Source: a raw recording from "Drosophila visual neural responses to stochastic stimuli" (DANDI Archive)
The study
The authors alter ion channel expression in single cell types of the fly's motion-detection circuit and ask how the timing of excitatory and inhibitory inputs relates to the speed tuning of the direction-selective neurons T4 (light edges) and T5 (dark edges).

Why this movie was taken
It is one of many recordings comparing manipulated flies with controls. Going by its label, this female is a genetic control: cac RNAi transgene with no target cell type. T4 and T5 neurons in the optic lobe of the living fly express GCaMP6f (brighter when calcium rises), imaged by two-photon microscopy (930 nm). The session used visual stimuli including sine-wave gratings; what was shown during this clip, and when, is not stored. Left: fluorescence, fixed contrast. Right: dF/F against each pixel's 25th percentile in this clip, from -28.5% (black) to +427.9% (white), dim pixels damped. The clip covers the first 780 of 12762 raw frames, 4 averaged per frame: 195 frames, 0 to 59.69 s, about 0.31 s apart, assuming the stated 13 Hz (the series header says 3 Hz, taken to be an error). Smoothed by 1 px; apparently already motion-corrected, so black margins and jumps may occur; bleaching not corrected. Horizontal stripes or uniform flicker are probably stray stimulus light. No scale; orientation may be rotated or mirrored; no structures labelled. The clip was not chosen for its content and may be uneventful.

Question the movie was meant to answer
Where and when, if at all, does calcium change in T4 and T5 neurons of this control fly during the visual stimulus session?

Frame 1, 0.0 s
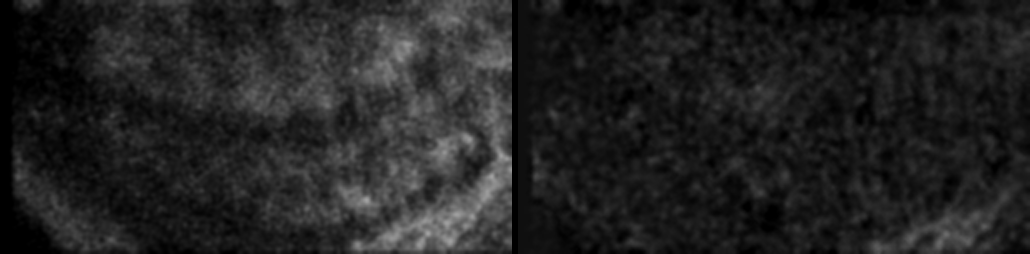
T4 and T5 neurons are the first direction-selective cells in the fly's motion pathway, with T4 signalling moving light edges and T5 moving dark ones. In known anatomy, T4 dendrites lie in the innermost medulla and T5 dendrites in the outer lobula; both send axons to four lobula plate layers, each tuned to one direction (PMC7655108). Each dendrite combines excitatory and inhibitory inputs from neighbouring points in visual space, and their relative timing helps set preferred direction and speed. Depolarization opens voltage-gated calcium channels, and GCaMP6f reports the resulting calcium rise. The cac gene encodes the main presynaptic calcium channel subunit, but without a target cell type the RNAi should be silent here, so the circuit should behave normally.

At this moment, most of the population looks close to rest. GCaMP6f gives two broad, dim zones of neuropil separated by a darker strip, plus a brighter band along the margin of the imaged tissue; which layers these are cannot be settled yet. dF/F is low and grainy almost everywhere, with no compartment clearly active. Only the stretch of the margin beside the dark border, at one end of the lower zone, is modestly above baseline. That could mean raised calcium there, but unbleached indicator at the start of imaging, stray stimulus light or a slightly different focus could look the same.

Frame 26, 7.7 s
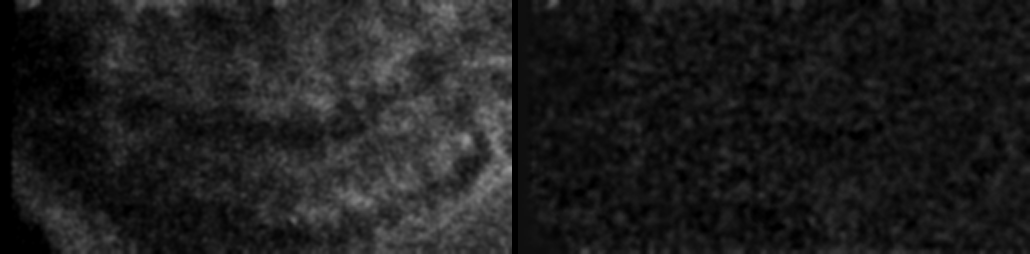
The T4 and T5 neurons stayed close to resting calcium over these eight seconds, with no layer or group of terminals rising and staying up. The early excess at the margin beside the dark border halved by 1.2 s and was gone by about 4 s, as its bright streak softened into a more even strip. GCaMP6f could fall that fast once calcium is cleared, but the outline also changed, so the brain moving slightly through the focal plane is at least as likely.

The neuropil of both zones also dimmed slowly, by about 10 to 20% between the first second and 6 to 7 s. Such a gradual, widespread fall could be bleaching, or diffuse calcium still declining from activity before the clip began; this interval alone cannot separate them. On top of it, dF/F became modestly higher and streaky across both zones around 1.2 to 2.5 s, then dropped back by 3.7 s. A direction-tuned response should concentrate in particular lobula plate layers, whereas this was scattered and came with shifts of the tissue, so it is probably mostly movement. This quiet fits neurons receiving no effective motion drive, though the stimulus timing is unknown.

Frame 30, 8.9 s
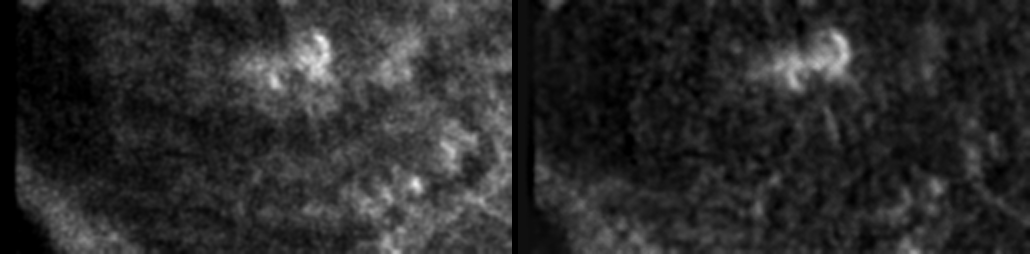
A small group of neighbouring T4/T5 processes is now strongly active, the first convincing calcium response in this clip. GCaMP6f rises faintly in one patch of the upper neuropil zone at 8.0 s, appears in a second patch beside it by 8.3 s, and keeps building until the two nearly merge at 8.9 s. The patches brighten in place over several frames, which movement alone would hardly produce. Probably sustained depolarization is letting calcium in faster than it is cleared, with indicator kinetics smoothing the climb.

T4 and T5 map visual space onto neighbouring columns, so such a confined response could reflect a local stimulus, or a wider one driving only neurons tuned to its direction. A thin process below the patches also brightens by 8.9 s, possibly a neurite of the active cells. A cluster in the lower zone and the marginal band on the side away from the dark border rise weakly as well. Both start by 8.3 s, before the tissue shifts at 8.9 s, so they are probably weaker responses to the same drive, although their exact extent at 8.9 s is less certain.

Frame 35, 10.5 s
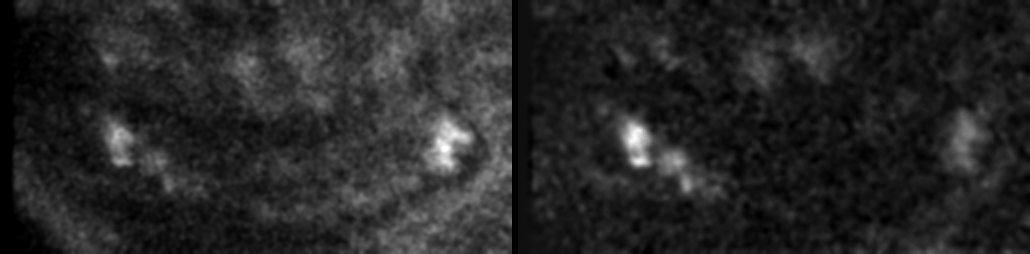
The active population is changing: the first T4/T5 group falls back toward rest while others take over, so input is reaching different processes at different times. The two upper-zone patches stay active to 9.8 s, then fade by 10.5 s, as expected when drive weakens, calcium is cleared and GCaMP6f unbinds it. A third patch in that zone rises and fades alongside them. Near the margin, a lower-zone cluster I had called uncertain builds in place from 8.9 to 9.8 s and is still raised at 10.5 s, so it is a real response.

At the far end of the lower zone, a chain of processes goes from barely visible at 10.2 s to strongly active at 10.5 s, while neighbouring tissue holds still. Such abrupt onset suggests strong, synchronous depolarization. The handover could come from a stimulus crossing retinotopic columns, or from a new direction recruiting differently tuned cells; unknown stimulus timing leaves both open.

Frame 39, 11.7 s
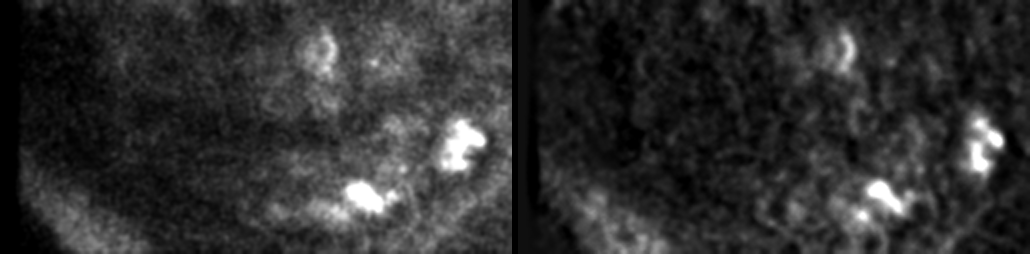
Activity now sweeps along the lower zone, with successive groups of T4/T5 processes becoming active and then quiet within about 1.2 s. The chain that lit up at 10.5 s has largely faded by 10.8 s as its neighbours brighten; the strongest signal then steps further along at 11.1, 11.4 and 11.7 s, in nearly equal steps and always toward the far, persistently active cluster. That cluster stays in place, so sideways drift of the tissue cannot explain the sweep. Because neighbouring columns view neighbouring points in space, an edge or bar crossing the visual field at a steady speed is the likeliest cause, favouring the first explanation in my last note. Calcium clearance and GCaMP6f unbinding would give the fading trail.

The marginal band joins in. It rises at 10.8 s at the end nearest the sweep's start, at least doubles along much of its length at 11.1 s, and by 11.4 s is strongest further along. The tissue barely moves sideways until 11.1 s, so this is probably a calcium wave in labelled neuropil viewing the same part of space, perhaps a dendritic layer. The persistent cluster surges at 11.7 s, when a curved upper-zone patch also becomes strong. Thin processes that appear near the margin beside the dark border could be active neurites or a slight change in focus.

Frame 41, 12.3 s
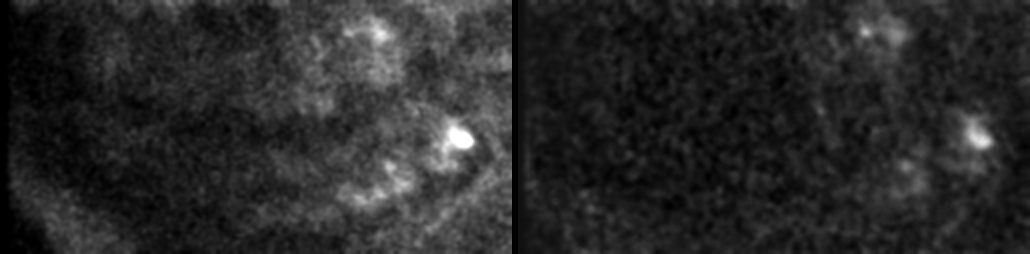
The T4/T5 sweep makes one more step and then the response collapses, suggesting that the drive to these processes is ending. In the lower zone, the trailing processes fade by 12.0 s while others nearer the far cluster brighten, but by 12.3 s the whole group is only weakly above baseline and never visibly bridges the gap to that cluster. The cluster stays strongly active to 12.0 s, then shrinks to one focus, so it is long-lasting rather than truly persistent.

Channel closure, calcium clearance and GCaMP6f unbinding could produce such a fall, but a slight change in focus may exaggerate its speed, since the tissue shifts here too.

In the upper zone, the curved patch survives to 12.0 s and is gone at 12.3 s, when a neighbouring patch further along in the same general direction appears. That parallel handover modestly supports a stimulus crossing retinotopic columns, with the two zones possibly being different layers viewing overlapping space.

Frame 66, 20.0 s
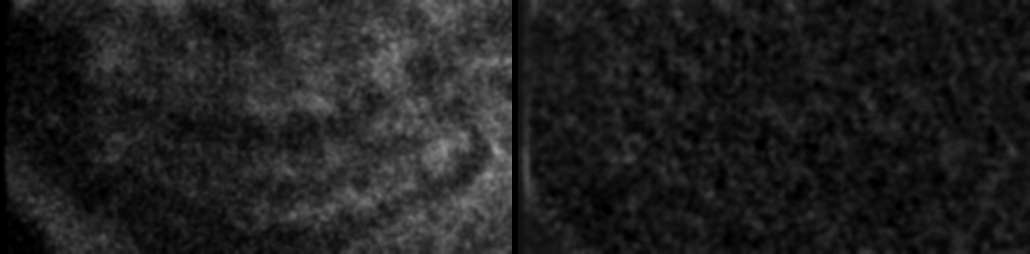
The T4 and T5 neurons have returned to rest and largely stay there, so the earlier activity was a discrete episode of a few seconds. By 13.5 s calcium has fallen to near baseline in every group active at 12.3 s, including the far lower-zone cluster. That cluster's neuropil remains visible as a dim patch beside its dark border through 20.0 s, so the tissue has not simply left the focal plane. This strengthens the reading that input ended, after which channels closed, calcium was pumped out and GCaMP6f unbound it. A diffuse excess of several per cent over the level at 6 to 7 s remains in the upper-zone neuropil, which could be slow calcium clearance, weak background drive or a slightly different focus.

At about 17 s a small lower-zone patch, well away from that cluster, rises weakly and is gone by 18.8 s. It could be a brief response in a few processes, but movement remains possible. The margin beside the dark border rises again between 13.2 and 13.8 s with no clear sideways shift, so a late local calcium rise and a small focus change are both possible. The quiet probably reflects a pause or an ineffective stimulus for these cells.

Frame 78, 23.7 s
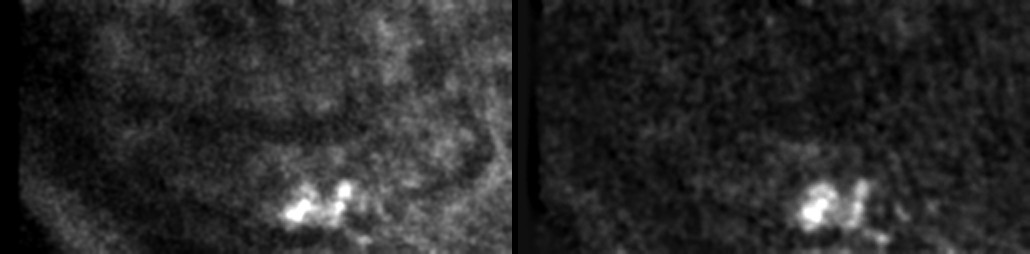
A second wave of activity is crossing the lower zone, so the T4/T5 neurons are being driven again after their rest. GCaMP6f first rises weakly in an upper-zone patch from 21.2 s, clearest at 21.8 s and fading after. A small lower-zone group, at the end away from the far cluster, becomes active at 22.5 s, and a longer strip beyond it follows at 22.8 to 23.1 s. By 23.7 s both have faded, while two adjacent groups further along, at rest at 23.1 s, are strongly active. The tissue shifts slightly at 23.7 s, but far less than the activity moves.

The direction matches the sweep near 11 s, and the activity follows the same track through the lower zone, which supports a stimulus crossing retinotopic columns. It is not an exact repeat: the response is weaker at the start, the paired upper-zone patches stay quiet and the marginal band hardly rises. The much stronger calcium rise in the two new groups could mean better-matched motion drive, denser labelled terminals there, or processes brought into better focus. Because the rest of the lower zone stays quiet, global excitation or stray light is unlikely.

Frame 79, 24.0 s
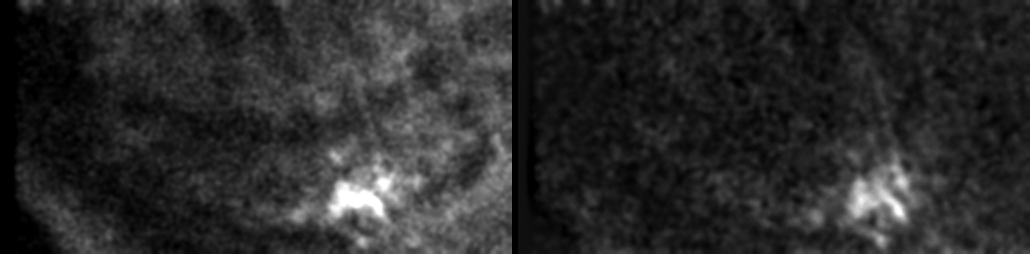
The second wave has moved one more step along the lower zone, passing from one set of T4/T5 processes to the next within about 0.3 s. The strongest group at 23.7 s is now only weakly above baseline, while the group beside it stays active and broadens, and branched processes beyond it, only faintly raised before, become strongly active. Losing one group while its neighbour stays active argues against a simple sideways shift and supports a stimulus crossing retinotopic columns. The first group's fall is fast even for GCaMP6f, so a slight change of focus may add to calcium clearance and unbinding.

A thin process now shows faintly from the active branches up toward the upper zone. It is probably a neurite of these cells, carrying a calcium rise or just coming into focus; if it is theirs, it hints that the two zones are physically connected. The upper zone itself shows no clear response.

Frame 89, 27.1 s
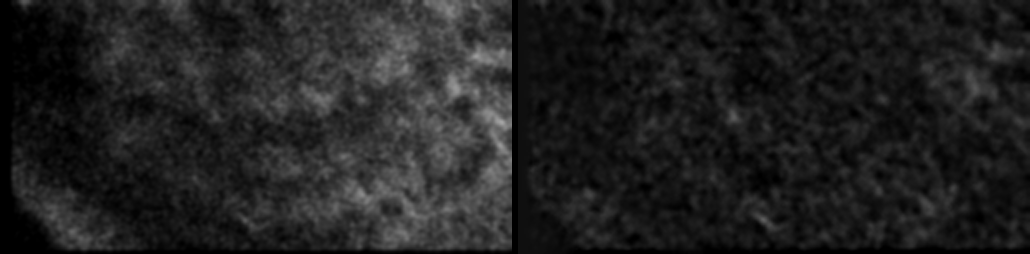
The second wave ends here: the T4/T5 processes at its front lose their drive and return to rest, and no group further along takes over. Most of the fall occurs between 24.0 and 24.6 s, when only thin, branched outlines of the same processes remain active. These weaken by 24.9 s, are barely distinguishable at 25.5 s and are gone by 26.2 s. A fast drop with a short tail fits closing calcium channels followed by calcium clearance and GCaMP6f unbinding, though tissue shifts at 24.6 and 25.5 s may exaggerate the speed. The stimulus probably left these cells' receptive fields or stopped, but its timing is unknown.

The faint thin process toward the upper zone also fades, so it gives little further support for a link between zones. Two small spots, one between the zones and one in the lower zone, rise by 26.2 s and are weaker by 27.1 s. They could be brief local responses, but the margin's outline changes too, so a shift in focus is equally plausible.

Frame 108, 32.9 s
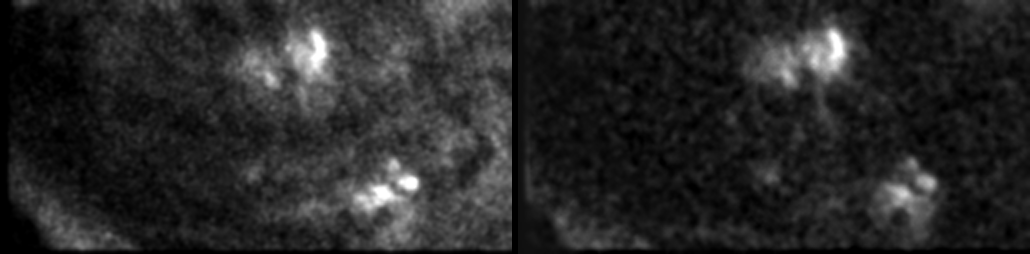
The T4/T5 neurons stay at rest for about five more seconds, then separate groups in both zones become strongly active almost together. Apart from a small lower-zone rise at 28.0 s that is gone by 28.9 s, GCaMP6f stays near baseline through 32.0 s. A compact, knobbly lower-zone cluster begins at 32.3 s, two adjacent upper-zone patches follow by 32.6 s, and all are bright by 32.9 s, while the neuropil around them keeps its dim pattern, so neither movement nor stray light explains it. Probably synchronous depolarization opened calcium channels in these few columns, and the knobs may be terminals or dendritic swellings.

The paired upper patches, with a thin process below, resemble the response at 8.9 s, which suggests similar cells were driven again, perhaps by a repeated or related stimulus. The process heads toward the lower zone but cannot be followed there, so it is probably a neurite of the active cells, not proof that the zones connect. The onset is faster than at 8.9 s, hinting at stronger or more abrupt drive. The marginal band rises modestly, as it did with these patches before, and the tissue holds still sideways, so this is more likely part of the response than a shift.

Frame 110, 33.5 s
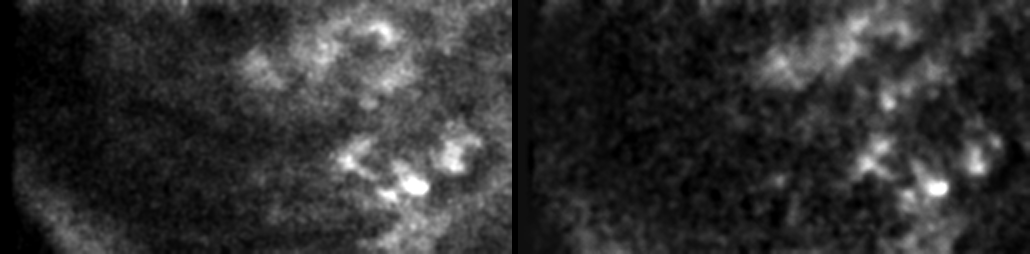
The response is recruiting more T4/T5 processes while its first groups begin to fall, so drive is spreading rather than simply ending. Both upper-zone patches strengthen to 33.2 s, then weaken by 33.5 s as a curved group further along becomes active. A row of small spots on the inner side of that zone, faint at 33.2 s, rises as well.

In the lower zone, a group beside the dark border starts at 33.2 s and broadens by 33.5 s, while a branched group on the opposite side of the knobbly cluster appears only at 33.5 s. One knob stays bright in place as its neighbours fade, so sideways drift cannot explain the change. The sharp loss of the brighter upper patch may still partly reflect a focus shift.

The upper-zone handover fits a stimulus crossing retinotopic columns. Recruitment on both sides of the lower cluster fits a single narrow edge less well, and suggests a broader pattern, such as a grating, or differently tuned cells joining.

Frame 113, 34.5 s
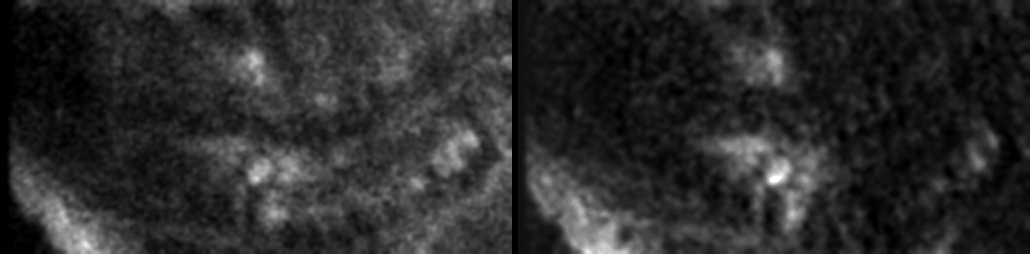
The activity is now travelling as a wave through the lower zone, away from the group beside the dark border. The T4/T5 processes in the branched group at 33.5 s hand over to a broader set beyond them by 33.8 s. The next set peaks at 34.2 s, and by 34.5 s the front is further along but much weaker. The dark-border group stays in place, strongest at 33.8 s and fading afterwards, so sideways drift cannot explain the advance. It is the far cluster of the earlier waves, so this wave runs the opposite way. It also runs in a different stratum, closer to the darker strip, while the track used by the first two waves is only weakly active. Known T4/T5 terminals are sorted into adjacent lobula plate layers preferring opposite directions (PMC5582866), so a reversed stimulus recruiting another layer would fit well.

In the upper zone, activity shrinks to a narrow streak at 33.8 s, then reappears further along in the same direction by 34.5 s. This supports both zones sampling the same visual space. A thin process at 33.8 s runs from below that streak to the lower active group, better evidence for a neurite linking the zones.

The marginal band at least doubles, starting at 34.2 s at one end and spreading by 34.5 s in the same direction as the wave, so calcium is probably travelling there too; the tissue shift is far smaller than this movement.

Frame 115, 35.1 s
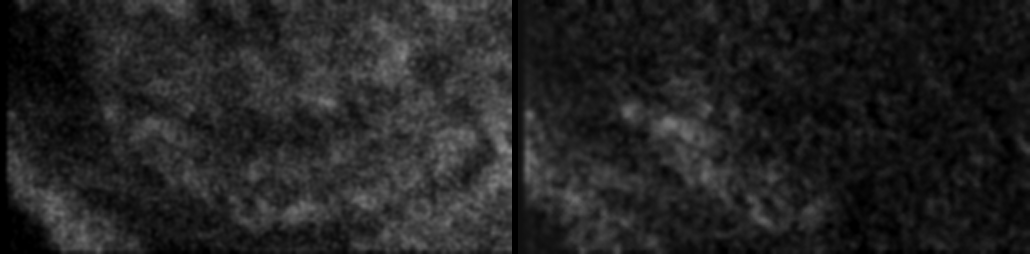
The wave takes one more step along the lower zone, then the response collapses. By 34.8 s a compact strip of T4/T5 processes beyond the previous front is strongly active, while the bright knob and the broad group behind it have mostly fallen. The neuropil at the dark border moves only slightly, far less than the activity does, so a stimulus crossing retinotopic columns remains the likeliest explanation.

By 35.1 s the strip is only modestly raised, with a faint spot just beyond it and a weak diffuse trail behind. Such a trail fits remaining calcium being cleared and GCaMP6f unbinding it after drive ends. The stimulus may have left the receptive fields imaged here or stopped.

The upper zone loses its patch by 34.8 s with no clear successor, so the two zones do not stay in step to the end. The marginal band fades first where it lit first and lasts longest at its opposite end, so its activity also travels with the wave before ending. The tissue settles back between 34.5 and 34.8 s, which may exaggerate the first drops, but it hardly moves between 34.8 and 35.1 s, so the final fall is probably real.

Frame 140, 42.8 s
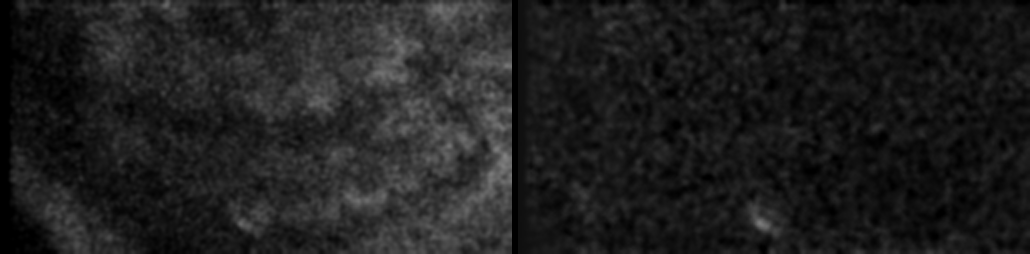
The wave is over and nearly all T4/T5 neurons have returned to rest, but one small lower-zone group then becomes active alone and stays raised for about four seconds. The strip and its trail are at baseline by 36.3 s, completing the calcium clearance and GCaMP6f unbinding inferred earlier. A cup-shaped cluster of processes, within the part of the lower zone the trail had crossed, is quiet at 37.5 s, rises weakly by 38.5 to 38.8 s, is clearest at 40.3 to 41.5 s and narrows to one focus by 42.8 s. Small tissue shifts come and go while the cluster persists, so sideways drift is an unlikely cause, though slow movement in depth is not excluded. The same site held the small lower-zone spot near 26 s, which came and went with a tissue displacement, so a process lying near the edge of the focal plane is a serious alternative to a calcium rise.

Unlike the waves, this signal does not pass to neighbouring columns. If it is calcium, drive may be reaching only a few cells, from a local or weakly effective stimulus or spontaneous input; repeated brief bursts could look equally sustained. A faint upper-zone patch at 38.8 s is gone by 40.3 s and is uncertain.

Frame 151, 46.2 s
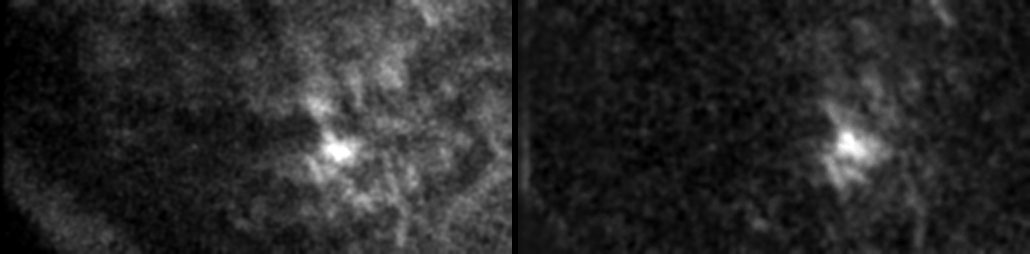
The T4/T5 neurons switch from one small, sustained signal to a new wave of strong activity. The lone lower-zone cluster stays weakly raised to about 45 s, so it lasts roughly seven seconds, and only a faint remnant is left afterwards. At 45.5 s GCaMP6f begins to rise in an upper-zone patch and a small lower-zone spot near the dark border. By 45.8 s several upper-zone patches and a branched group below the darker strip are strongly active. At 46.2 s the patches have mostly fallen, and a compact, branched group straddling the darker strip, one step further from the dark border, dominates. Such a steep rise and handover suggest synchronous depolarization of neighbouring cells in turn, probably by a renewed moving stimulus.

A short, bright process joins this group to an upper-zone patch already visible at rest, strengthening the case that neurites of these cells link the zones, though overlap in depth could mimic this. New thin processes and an altered dark border suggest a focus shift, so the weaker, diffuse rise around the group is uncertain.

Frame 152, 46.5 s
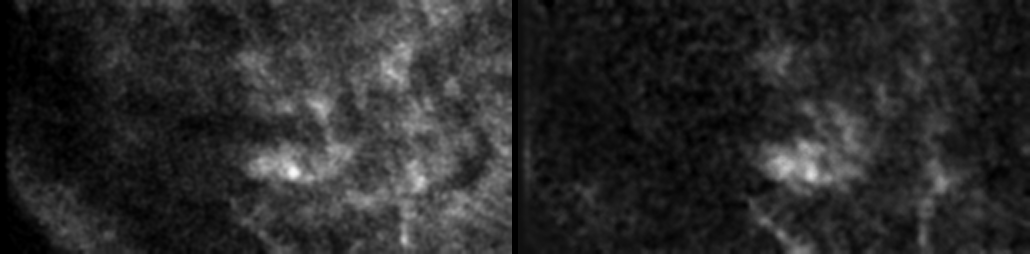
The activity passes sideways to neighbouring T4/T5 processes within about 0.3 s, so drive is moving on rather than simply spreading. The compact group that was so bright at 46.2 s is now only modestly above baseline. A broader, lumpy strip of lower-zone processes beside it, on the side toward the marginal band and close to baseline before, is strongly active. The resting upper-zone patch and a thin process below stay nearly in place, so sideways drift cannot explain this step. A stimulus crossing retinotopic columns again fits best. With the step between 45.8 and 46.2 s, the direction is now clear: away from the dark border, and along the same stratum near the darker strip as the wave at 34 s.

The short process under the resting patch remains dimly visible as its calcium signal falls, which supports a real neurite there. The first group's drop is very fast for GCaMP6f. An oblique thin process appears below the active strip, starting at the site of the earlier lone cluster; a focus shift may contribute, although the tissue hardly moves sideways. The weak rise around a vertical process further away is uncertain for the same reason.

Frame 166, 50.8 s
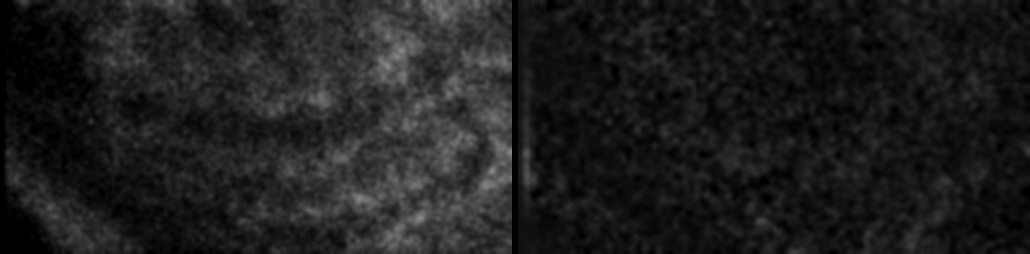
The wave takes two more steps and then ends, and the T4/T5 neurons return to rest. By 47.1 s the lumpy lower-zone strip has fallen, and a narrower group beyond it, on the side away from the dark border, is strongly active. At 47.4 s that group too has faded, and a small curved group at the far end of the zone, near the darker strip, is briefly active. These steps continue the direction of the last note, matching the wave near 34 s and opposite to the first two. A stimulus crossing retinotopic columns in that direction remains the likeliest cause. The marginal band rises only weakly, unlike at 34 s, so the two stimuli were probably not identical.

The far-end group is near baseline by 48.0 s, while a weak, diffuse signal around the earlier strip lingers to about 49 s, probably calcium still being cleared and GCaMP6f unbinding it.

The oblique process below outlasts the wave, staying bright in place to 48.6 s and fading afterwards. Its brightest part is at the lone cluster's site, so it is probably the same process. It could be a neurite with prolonged calcium, or one held in focus for a while. Small bright spots nearer the dark border at 47.1 s are similarly ambiguous. A strand there at 49.5 to 50.2 s, gone by 50.8 s, is probably a tissue shift.

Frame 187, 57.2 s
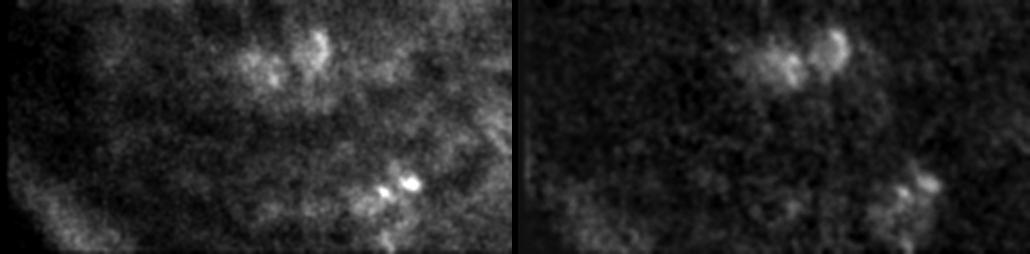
The T4/T5 neurons rest through 56.0 s, then separate groups in both zones become strongly active by 57.2 s. The pattern and order closely resemble 32.9 s: a lower-zone cluster with two intense knobs starts first, at 56.6 s, and two adjacent upper-zone patches, one with a bright curved rim, follow at 56.9 s. Probably a renewed moving stimulus depolarized these columns together and opened calcium channels, and the knobs may be terminals or dendritic swellings. The paired patches have now appeared near 9, 33 and 57 s, a spacing of about 24 s that suggests a repeating stimulus schedule. However, the first two responses led to waves in opposite directions, so the stimulus need not be identical each time.

Before this, the site of the earlier lone cluster is weakly raised around 51.7 to 52.9 s, undetectable at 54.2 s and weak again at 55.1 to 56.0 s. Perhaps this is spontaneous or weakly driven activity, or a process near the edge of focus. The marginal band rises modestly at 57.2 s with almost no sideways shift. It has now done so each time with the paired patches, so it is probably part of the response.

